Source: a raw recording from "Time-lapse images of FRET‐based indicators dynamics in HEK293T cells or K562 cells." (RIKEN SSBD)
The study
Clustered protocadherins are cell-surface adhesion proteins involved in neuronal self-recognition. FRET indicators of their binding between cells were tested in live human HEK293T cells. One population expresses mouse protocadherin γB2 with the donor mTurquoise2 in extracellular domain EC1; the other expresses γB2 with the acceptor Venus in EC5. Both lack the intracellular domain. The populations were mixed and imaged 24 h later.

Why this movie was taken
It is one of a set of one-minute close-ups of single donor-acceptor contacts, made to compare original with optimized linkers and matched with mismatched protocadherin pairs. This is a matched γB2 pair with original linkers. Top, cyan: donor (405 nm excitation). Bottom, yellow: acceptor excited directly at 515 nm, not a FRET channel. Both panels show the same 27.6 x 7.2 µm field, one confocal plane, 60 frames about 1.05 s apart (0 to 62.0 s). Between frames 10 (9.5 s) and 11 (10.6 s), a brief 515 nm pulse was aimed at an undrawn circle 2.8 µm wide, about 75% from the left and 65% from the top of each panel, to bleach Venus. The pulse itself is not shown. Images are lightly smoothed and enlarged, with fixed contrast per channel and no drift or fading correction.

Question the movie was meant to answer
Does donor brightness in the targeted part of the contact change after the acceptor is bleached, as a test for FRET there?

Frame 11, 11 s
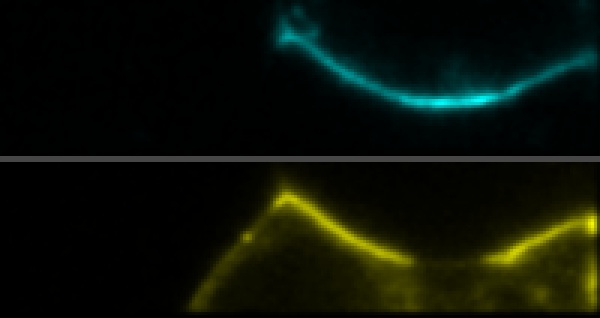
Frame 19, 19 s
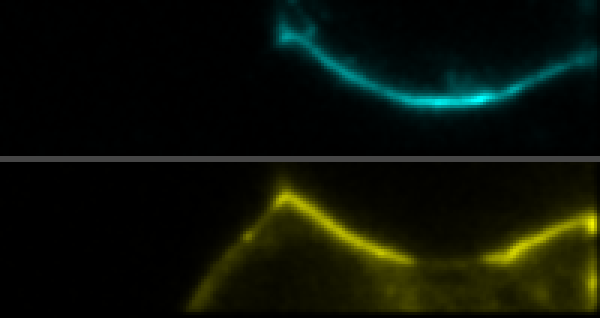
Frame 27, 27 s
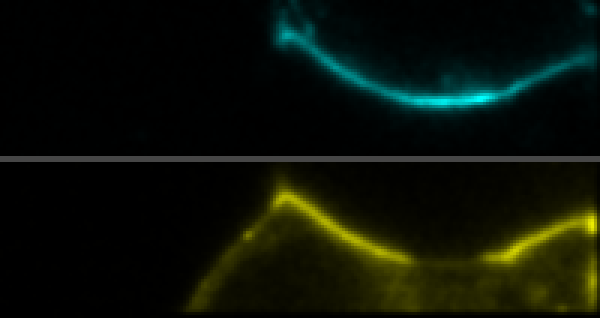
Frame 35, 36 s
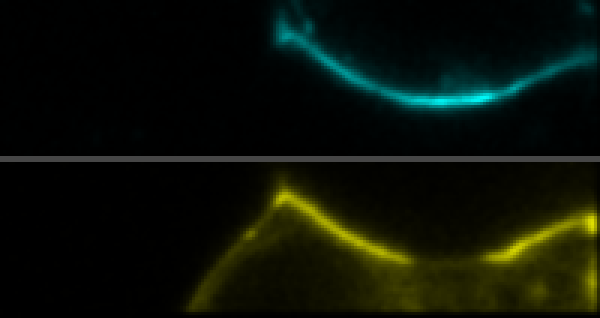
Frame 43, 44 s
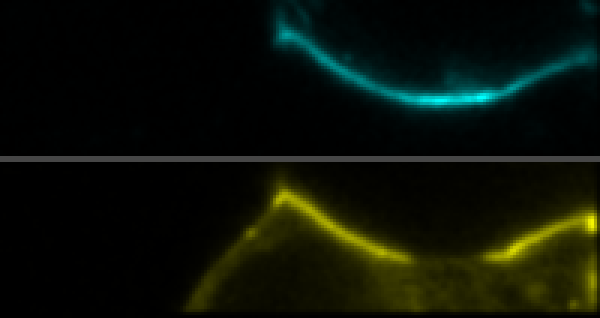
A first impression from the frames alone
ΓB2 lacking its intracellular domain barely exchanges in the contact. Seen: the Venus gap keeps its width and both fairly sharp ends for about 51 s, with no sustained refilling from the flanks. Inference: the tail is absent, so cytoplasmic anchoring through it cannot explain the hold. Trans binding plus cis assembly into a large array probably fixes the molecules. Alternatives are a fold or another diffusion barrier, a crowded contact, or co-assembly with endogenous proteins. Free membrane was not bleached, so the slowness is not yet shown to be specific to the contact.

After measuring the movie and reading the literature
Tailless protocadherin barely moves within cell contacts
When a 3-micrometre stretch of fluorescent, tailless protocadherin γB2 was bleached at a contact between two cells, almost no unbleached protein moved in from the sides during the next 50 seconds, in six of six movies examined; why it is held was not tested.

Clustered protocadherins let cells recognise each other. How tightly they are held once a contact has formed is rarely measured. This movie was a FRET test, but bleaching Venus in part of the contact is also a recovery experiment on acceptor-tagged γB2 without its intracellular domain. The tests that would show why it is held (bleaching free membrane, binding mutants, mismatched pairs, full-length protein) are not among the listed movies and could not be run.

The observation holds. After local background subtraction and flank correction, Venus in the gap went from 0.096 to 0.114 of its starting level over about 50 s, about 2% of what was lost. The gap kept its width (3.56 to 3.54 µm at half depth) and sharp ends. Fitting lateral diffusion gave D of 0-0.0008 µm²/s; the same fit recovered known values from simulated data, and mobility like that of LI-cadherin would have refilled the gap centre to about 0.6. Intracellular Venus bleached by the same pulse partly refilled (0.50 to 0.63), so the frames can show recovery, though that is not a membrane control. Recovered fractions were 0.002 to 0.032 in 6 of 6 movies, with both linker sets.

The hold is not absolute. Three movies had small positive slopes. One post-optimization movie fitted 0.0026 µm²/s with zero excluded, confounded by movement and the frame edge; upper limits were below 0.005 in 6 of 6 but below 0.001 in only 2. The contact outside the target lost 3-6% at the pulse, so a small fast pool could be missed.

The interpretation is partly supported. Because the tail is missing, anchoring through it cannot explain the hold. Donor brightening of 1.25-1.3x over the gap shows that many molecules were bound across the contact, and tailless γB4 forms an ordered zigzag array (PMC11830823). Trans binding plus cis assembly is therefore a good explanation, but an inference. Trans binding alone, crowding, tag effects and co-assembly with endogenous proteins remain open.

The source paper (PMC8593154) plotted Venus over time (Fig. 2d), so the flat trace is probably in print; I found no discussion of mobility. What is new is the measured limit and its contrast with other cadherins: tailless E-cadherin at junctions was no more immobile than a non-binding mutant (PMC4728362), and LI-cadherin moved at 0.12 µm²/s (PMC3478510), at least about 25 times faster, across laboratories. No published mobility measurement for clustered protocadherins turned up in my searches of open papers.

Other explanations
1. Trans binding alone, without a cis array. Slow unbinding, rebinding and pairing to a partner membrane could hold molecules. Untested. Against: trans-bound LI-cadherin still moves at 0.12 µm²/s. About 14%.
2. General slowness of any large membrane protein (crowding, cortex corrals). Free membrane was not bleached. Against it as a full explanation: a binding-dead E-cadherin mutant at junctions is about 31% immobile, hence mostly mobile. About 10%.
3. Tag or overexpression effect: Venus or mTurquoise2 in the ectodomain, weak fluorescent-protein dimerisation, very dense packing. It holds with both linker sets, but all constructs carry tags. Untested. About 9%.
4. Cis co-assembly with endogenous adhesion proteins that have tails. Untested. About 4%.
5. Fold or diffusion barrier at the gap ends. Against: the gap follows the bleach spot at different contact positions in 6 of 6 movies, with width close to the aimed circle. About 1%.
6. Depleted reservoir or fading hiding recovery. Against: bright flanks several µm long in the main movie, and correction was applied. About 2%. A fast mobile pool emptied during the pulse could remain hidden; the 3-6% loss outside the target suggests it is small, at least in this plane (inference).

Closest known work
NEAREST: PMC8593154 (passages opened): same constructs and assay; Venus after bleaching plotted in Fig. 2d; no lateral mobility claim found. Left as new: the flank-corrected recovery, the diffusion limit and its repeat in 6 contacts.
PMC11830823 (opened): γB4 without its intracellular domain forms an ordered zigzag at HEK293 interfaces, full length does not. Same family and truncation; structure only, no match for FRAP, bleach or recovery.
PMC4728362 (opened): FRAP of E-cadherin mutants. Tailless E-cadherin was NOT held by cis/trans contacts: immobile fraction fell to that of the non-binding mutant (about 31% against 59% for wild type). Same question, opposite result, different cadherin.
PMC3478510 (opened): LI-cadherin at HEK293 contacts recovers fully within minutes, D 0.12 µm²/s. It quotes about 0.0007 µm²/s for the slow E-cadherin fraction, similar to the best fits here.
PMC8901172 (opened): cis and trans affinities of clustered protocadherins; no mobility data in the passages returned.
PMC10544333, PMC4660814 and PMC3847041 (opened): no match for photobleaching or mobility terms.
PMC9407605 (ordered assemblies at cell interfaces) could not be opened.

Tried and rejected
Fading as the cause of apparent non-recovery: the flank faded 0.93 to 0.83 in the main movie, but the corrected ratio still rose by only about 0.02. Insensitive method: rejected, because simulated D of 0.0003-0.12 was recovered and the bleached intracellular haze partly refilled in the same frames. Saturation or repeated frames: none after the pulse. Special fold in this one contact: rejected by repeats. Apparent filling in 06 at the vertex and narrowing in Post_08: attributed to cell movement, not proven. An error-function fit failed in main and 03; level crossings were used instead, and these gave no half-depth width in Post_07. Persistent donor patch as evidence of donor immobility: rejected as not informative. My first wording, D at or below 0.001 in most movies, was narrowed: only 2 of 6 upper limits are that low.

